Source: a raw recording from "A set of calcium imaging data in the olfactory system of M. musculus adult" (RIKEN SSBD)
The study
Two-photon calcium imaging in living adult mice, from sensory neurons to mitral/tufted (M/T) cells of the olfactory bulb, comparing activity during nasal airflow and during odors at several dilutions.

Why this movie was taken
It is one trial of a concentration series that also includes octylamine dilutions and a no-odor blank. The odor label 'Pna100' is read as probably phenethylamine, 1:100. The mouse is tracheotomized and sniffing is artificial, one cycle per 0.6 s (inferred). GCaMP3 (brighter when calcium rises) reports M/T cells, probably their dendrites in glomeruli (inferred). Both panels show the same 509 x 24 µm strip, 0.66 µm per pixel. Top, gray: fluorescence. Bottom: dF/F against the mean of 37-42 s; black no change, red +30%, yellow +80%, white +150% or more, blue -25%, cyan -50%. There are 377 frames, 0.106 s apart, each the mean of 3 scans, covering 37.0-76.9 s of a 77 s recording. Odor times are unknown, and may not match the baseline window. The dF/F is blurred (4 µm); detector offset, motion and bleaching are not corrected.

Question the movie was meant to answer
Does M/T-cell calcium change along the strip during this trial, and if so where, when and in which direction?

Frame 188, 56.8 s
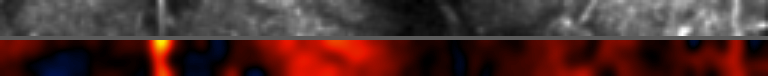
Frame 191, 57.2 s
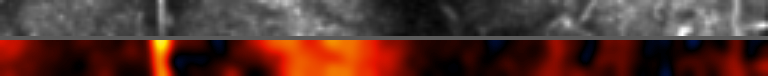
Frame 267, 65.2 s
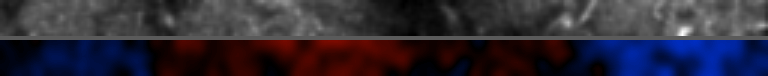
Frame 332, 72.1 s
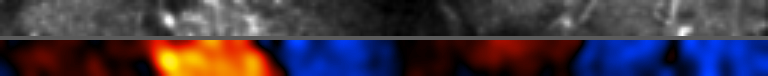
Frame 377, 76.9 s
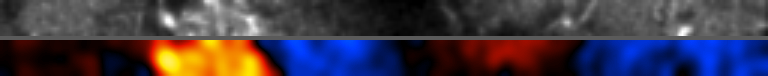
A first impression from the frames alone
A glomerulus nearly silent during odor becomes the brightest in the strip after odor, jumping when the sniff rhythm stops. Seen: the inner half stays within a few percent of baseline through the odor response. It rises to about 13% by 70 s, about 36% at 71 s and 74% near 74.4 s, and ends near 60%, while the outer half falls below baseline. No 0.6 s pulsing is evident. From the notes: without odor the same half rises only 5-13%, and octylamine trials give larger delayed rises. Known: GCaMP3 decays within about a second, so a plateau of more than 6 s needs continuing calcium entry if it is calcium. Inference: retained odor in still air, loss of airflow-locked inhibition, or a prolonged network state after odor. It would mean that airflow can hold down an odor-primed glomerulus.

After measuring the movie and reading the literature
Late odor-dependent brightening in one glomerulus, steepening when airflow stops
In one mouse, one small unit of the smell centre stays almost silent while odor is delivered and brightens seconds later in 4 of 4 odor trials, with an extra rise when artificial sniffing stops that is clear in 3 of them and very small in the single trial without odor.

What is missing comes first. No trial varies the delay between odor and flow stop, keeps air flowing, or images sensory axons, and there is one trial per condition in one mouse with one blank. The cause is untested.

The patch beside the dark gap behaves as one glomerulus-like unit. During the prompt phenethylamine response its neighbour brightens by 32% and pulses with each artificial sniff, while this unit changes by about 3%. It then climbs to 74% at 74.6 s, as the neighbour falls below baseline when the rhythm ends at 70.2 s. The unit keeps its own texture and its surroundings stay registered, so motion and focus do not explain it. Averaging, blur and excerpting cannot create such a rise in fixed pixels.

The same pixels brighten in 4 of 4 odor trials (maps correlate 0.90-0.97) and little in the blank. With octylamine, onset is 60.8 s at 1:300, 62.5 s at 1:900 and 71.2 s at 1:2700, though dilution is confounded with recording order. At the two stronger doses the rise develops while sniffing continues. It is therefore a slow odor response that does not require stopped airflow. In the phenethylamine trial, too, a ramp starts about a second before the stop.

Does the stop add anything? Against shifted times within the same late, airflow-on phase, the slope change at the stop is outstanding in 3 of 4 odor trials: 0.197 against at most 0.057, 0.161 against 0.029, 0.195 against 0.056. In octylamine 1:300 it is not distinguishable: 65% of shifted steps are as large. The blank shows a small step, 0.058, above its own shifted times, so a minor rise at the stop may not need odor.

Two mechanisms remain close. Airflow may suppress the unit through inhibition; other weakly pulsed patches also rise after the stop, even in the blank. But the outer neighbour falls similarly in every trial, so odor priming is needed as well. Alternatively, retained or slowly arriving amine keeps driving matching sensory neurons. Published glutamate imaging shows slow, concentration-recruited input to weakly responsive glomeruli (PMC8059884). Post-odor M/T activity in glomeruli other than the ON ones is known (PMC13066794), and pressure-evoked responses at odor removal occur with clean air (PMC6768483).

The observation is confirmed. That airflow holds down an odor-primed glomerulus is partly supported, for this one glomerulus. What may be new is the odor-history-dependent rise at airflow arrest. The source paper could not be read.

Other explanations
A. Retained odor in still air, or slow arrival of sticky amines at matching sensory neurons (0.4). For: both labels read as amines, onset follows dilution, and the patch at columns 200-245 also shows a late rise in Oca300 and a further +0.17 after the stop that then decays. Against: the promptly responding outer patch falls below baseline at the stop. Sensory input was not imaged.
B. Post-odor (OFF) or persistent circuit activity with no role for flow (0.2). For: the Pna100 ramp starts about 1 s before the stop, Oca300 shows no step beyond its own late fluctuations, and Oca900 rises almost as steeply in mid-ramp. Against: in 3 of 4 trials the slope change at the stop exceeds every shifted time.
C. Drift of excitability over trials (0.1 as contributor). For: the only blank has the lowest file number (12), and the concentration order follows file number (14, 15, 16), so dilution and order are confounded. Against: the step is not monotonic with file number (0.13, 0.38, 0.26, then 0.50 for file 18).
D. Focus shift, motion or display artefact (0.03). Against: registration and structure correlations, and neighbours changing in the opposite direction.
E. Blood-volume or pH change (0.02). Against: intensity more than doubles within one sharp-edged patch.

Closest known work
Nearest: PMC13066794 (opened, passages read): mouse M/T glomerular dendrites show OFF responses after odor, in glomeruli different from the ON ones, lasting seconds, proposed to come from release of odor-evoked inhibition. Same: ON and OFF units differ, dendritic calcium. Differs: awake breathing mice, fixed concentrations, no airflow arrest.
PMC8059884 (opened, passages read): higher concentration recruits slowly increasing glutamate signals in weakly responsive glomeruli, and M/T calcium tracks glutamate. Same: slow, concentration-dependent recruitment, favouring an input-side cause. Differs: short odor presentations, no flow stop.
PMC6768483 (opened, section read): some lateral-bulb glomeruli respond at odor removal because of a pressure change, mostly at low concentration. Differs: clean air suffices there, and the signal is presynaptic.
PMC13116878 (opened, passages read): plugging a nostril lowers basal glomerular activity, opposite in sign.
PMC3027679 (opened, a check, my phrases did not match; abstract only): flow rate reshapes rat bulb odor responses. PMC11908152 (opened, a check, no match).
Not opened, seen in a reference list: Matsumoto 2009 (persistent mitral discharge), Patterson 2013 (odor afterimage).
Left as new: the added rise at airflow arrest that is much larger after odor than in the one blank.

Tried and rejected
Motion or focus: rejected. Repeated frames or saturation: none that matter. Slow wave across the patch: half-rise times differ by 0.3 s at most. Flow stop as sole trigger: rejected, because the rise starts about 8-9 s earlier in Oca300 and Oca900 and about 1 s earlier in Pna100. Release from the outer neighbour alone: rejected as sufficient. My first claim of a step in 4 of 4 odor trials used a quiet pre-odor null; against late-phase shifts it drops to 3 of 4. 'Silent during odor' holds for columns 60-85 only: the thin line at columns 52-54 rises 37% during odor and may be a separate process. Trial 19 could not be opened.
Processing: each frame averages 3 scans and dF/F is blurred by 4 um, so edges and timing finer than about 0.1 s are uncertain, but neither can create a 10 s rise in fixed pixels. The clip ends at 76.9 s, so decay is not seen, and starts at 37 s, so earlier history is unknown. Bleaching would lower the signal.

